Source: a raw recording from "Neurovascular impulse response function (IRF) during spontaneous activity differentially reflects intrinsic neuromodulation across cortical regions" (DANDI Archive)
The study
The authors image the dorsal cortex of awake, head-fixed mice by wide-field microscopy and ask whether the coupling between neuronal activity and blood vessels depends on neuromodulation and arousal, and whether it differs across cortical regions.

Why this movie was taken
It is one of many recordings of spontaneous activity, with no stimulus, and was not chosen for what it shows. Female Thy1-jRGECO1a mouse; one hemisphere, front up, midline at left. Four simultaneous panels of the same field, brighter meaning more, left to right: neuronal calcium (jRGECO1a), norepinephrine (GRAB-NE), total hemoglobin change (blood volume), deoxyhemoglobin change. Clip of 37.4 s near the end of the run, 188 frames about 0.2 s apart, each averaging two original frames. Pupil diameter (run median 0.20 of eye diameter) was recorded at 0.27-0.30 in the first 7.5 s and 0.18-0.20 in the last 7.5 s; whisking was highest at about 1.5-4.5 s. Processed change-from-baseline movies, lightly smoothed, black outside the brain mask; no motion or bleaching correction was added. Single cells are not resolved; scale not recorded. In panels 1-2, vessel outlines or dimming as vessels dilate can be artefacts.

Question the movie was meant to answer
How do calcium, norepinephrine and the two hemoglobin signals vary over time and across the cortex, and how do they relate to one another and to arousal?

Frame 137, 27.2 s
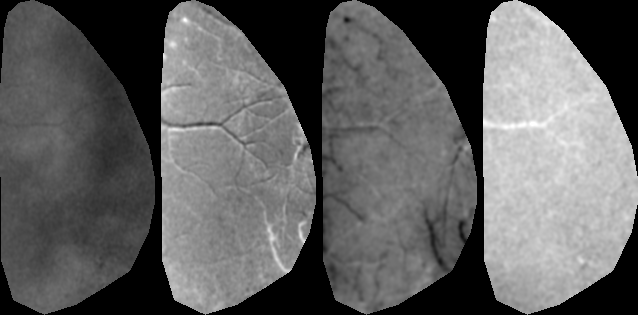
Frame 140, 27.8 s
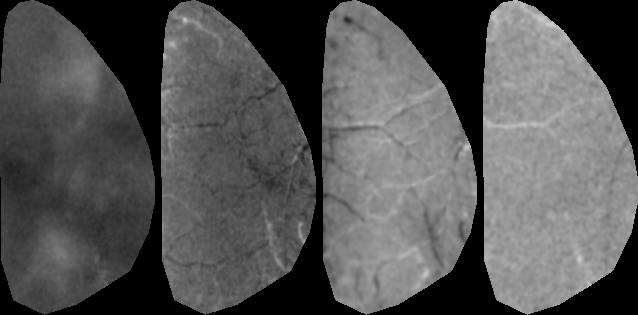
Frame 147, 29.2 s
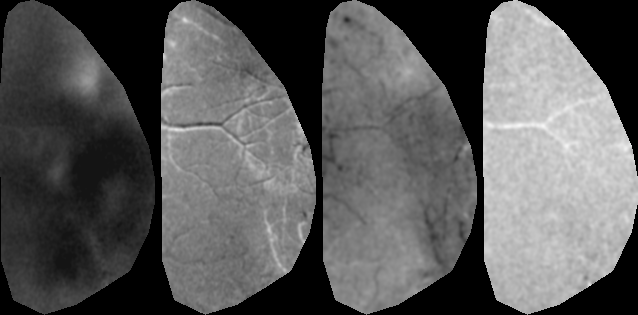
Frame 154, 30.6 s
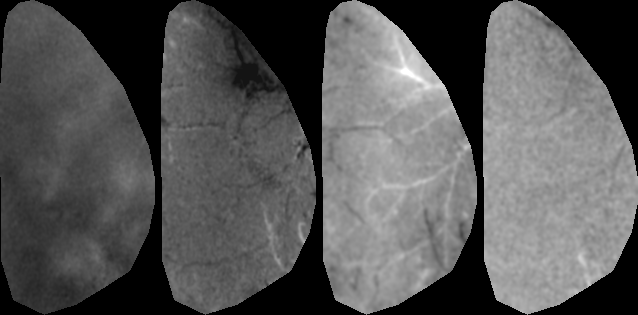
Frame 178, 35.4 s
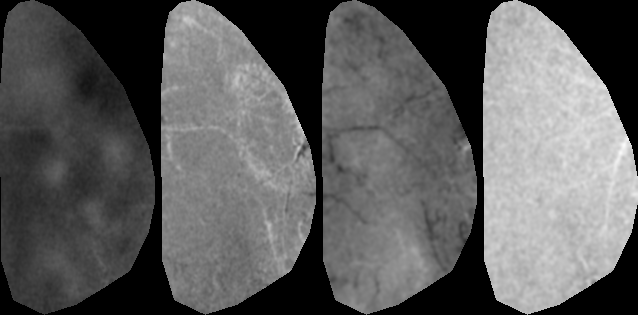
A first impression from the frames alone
Lateral neurons drop together into brief, sharply bounded silences while the pupil is small. Seen: lateral calcium falls to the display floor at 29.2 s, 0.4 s after a lateral burst at 28.8 s. It falls again over a larger lateral territory at 35.2 s, with a fairly sharp medial border, and is largely gone by 35.4 s, when a small focus brightens inside the same territory. A lateral burst follows at 36.2 s. None of the frames shown from the early, large-pupil period has a trough this deep, although a weaker anterolateral dark band appears at 6.2-6.4 s. Known: local off-periods occur in drowsy or quiet animals. Inference: these may be local down states in an otherwise awake cortex, with a rebound. Blood volume was low or falling, so absorption should have brightened calcium rather than dimmed it. The lower baseline late in the clip makes the floor easier to reach.

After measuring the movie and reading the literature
Brief lateral calcium dips look like ordinary fluctuations
Two brief drops in neuronal calcium at the side of a mouse's cortex are real, but comparable dips occur in all five other movies opened and in randomised versions of the same data, so they do not show that neurons fell silent, although whether small pupils make them somewhat commoner stays open.

Tests that could not be run come first: spiking or LFP, raw reflectance, and whole-run unclipped data were unavailable, so silence itself is untested. Two tests came out partly against my own reading: pupil and locality.

Both dips exist (2 of 2). Lateral calcium falls to the display floor at 29.2 s (6% of the mask) and 35.2 s (10%), more than in any other frame, each for about 0.4 s. Only 35.2 s is strictly lateral; at 29.2 s the rest of the cortex falls as well. Only 29.2 s has an unusually steep edge, and clipping exaggerates edges.

Calcium follows the pupil down through the clip (rho 0.92), lowering the lateral baseline by nearly 5% dF/F, so late dips hit the floor more easily. Once baseline is removed they rank 4th and 5th by area, or 4th and 3rd with a shorter window. Surrogates with the same spectrum and spatial correlations match both areas (0 of 2 exceed) and give deeper tails, though bursts inflate surrogate variance and clipping shortens the real tail. Lateral activity is skewed to bursts in 6 of 6 movies. Similar dips occur in 5 of 5 other movies, including dips with flat cortex elsewhere; these come from three mice, one the same animal.

The pupil evidence cuts the other way. In this clip all 4 flat-elsewhere dips occur at smaller pupil, and both large-pupil dips also involve other cortex. Across movies, trough area leans weakly to small pupil in 4 of 5 (circular-shift p < 0.05 in 3, uncorrected), but not in the same mouse's other movie, and 9 of 28 flat-elsewhere dips lie above median pupil. Larger slow fluctuations in quiet wakefulness are already known.

Blood is an unlikely cause. Low calcium overlaps low blood volume in both frames (r about 0.5), but calcium recovers within 0.2 s while hemoglobin stays low, and hemoglobin with NE predicts almost none of the drop.

I conclude that these are low phases of ordinary spontaneous activity (about 72%); local off-periods remain possible (about 23%), and the two overlap. Local deactivation in quiet wake is described in PMC6331430 and brief local off-periods in PMC4686423. The record does not mention such dips; the paper was not found. What would be left as new, single mesoscale calcium off-periods tied to pupil, is not shown here.

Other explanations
1. Local down/off-state in quiet wake or drowsiness, about 23%. For: 0.4 s duration, 1 of 2 strictly lateral, the lean to small pupil, bursts around the dips. Against: 0 of 2 exceed surrogate; no spiking, LFP or sleep scoring. It overlaps with the preferred account, since quiet-wake fluctuations may include partial down states.
2. Haemoglobin absorption or over-correction, about 4%. For: low calcium overlaps low HbT in 2 of 2 frames (r 0.50 and 0.48; 95th percentile of frames 0.51). Against: calcium recovers within one frame while HbT stays low; haemoglobin plus NE explains 7-11% of fast ROI variance and predicts +0.06 and -0.18% against -2.29 and -2.62%. Uncorrected absorption has the opposite sign.
3. Illumination, motion or dropped-frame artefact, about 1%. Against: bright foci within the same frames, vessels in place, no matching jump in other panels. Raw channels not available.

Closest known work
Nearest, PMC6331430 (opened in passages): review; cortical activation or deactivation occurs locally across areas in awake rodents, especially in quiet wakefulness, citing Vyazovskiy 2011 and Fernandez 2017. Same: local, quiet wake. Differs: LFP, periods rather than single dips. Left as new: only single calcium dips at mesoscale, not shown to be distinct.
PMC4686423 (opened in passages): off-periods of tens to hundreds of milliseconds in a restricted region. Differs: induced by thalamic reticular stimulation, units recorded.
PMC12632314 (opened in passages): local ON/OFF periods imposed optogenetically in awake mice. Differs: imposed, spiking measured.
PMC5648115 (opened in passages): awake and anaesthetised Thy1-GCaMP6 wide-field delta-band calcium. Differs: connectivity maps.
PMC7758068 (opened; abstract and reference list only): head-fixed mice often fall asleep during imaging.
PMC11177117 (opened in passages): imaging system.
Vyazovskiy 2011 was not opened, only seen cited.

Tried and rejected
My first comparison subtracted the field median; several 'lateral troughs' it found are medial bursts seen in relief, so its counts are replaced by a check. The 6 s median also flags dips beside long bursts (frames 183-185) and produced the 7.2 s comparison, which the shorter window does not confirm. The maximum area 0.65 in a check belongs to frame 124, not to either dip. My earlier statement of no consistent pupil link is withdrawn: circular-shift tests lean to small pupil in 4 of 5 (pupil interpolated from 25 bins, five tests uncorrected). Floor-pixel ranking is confounded by baseline. Haemoglobin and NE regression did not explain the dips. Rebound not tested against a null. The lateral ROI is by image position, not atlas.
Could processing produce it? Averaging two frames and sampling at 0.2 s (0.3 s in one movie) cannot create a regional dip, but undersamples it, so duration and rate are uncertain. Smoothing is 1 px. Clipping creates the flat floor and sharpens edges. The excerpt was drawn from the half of the run with most pupil change, so falling baseline and pupil are confounded with clip time. Detrending or correction by the authors could set the baseline but not a 0.4 s regional dip.

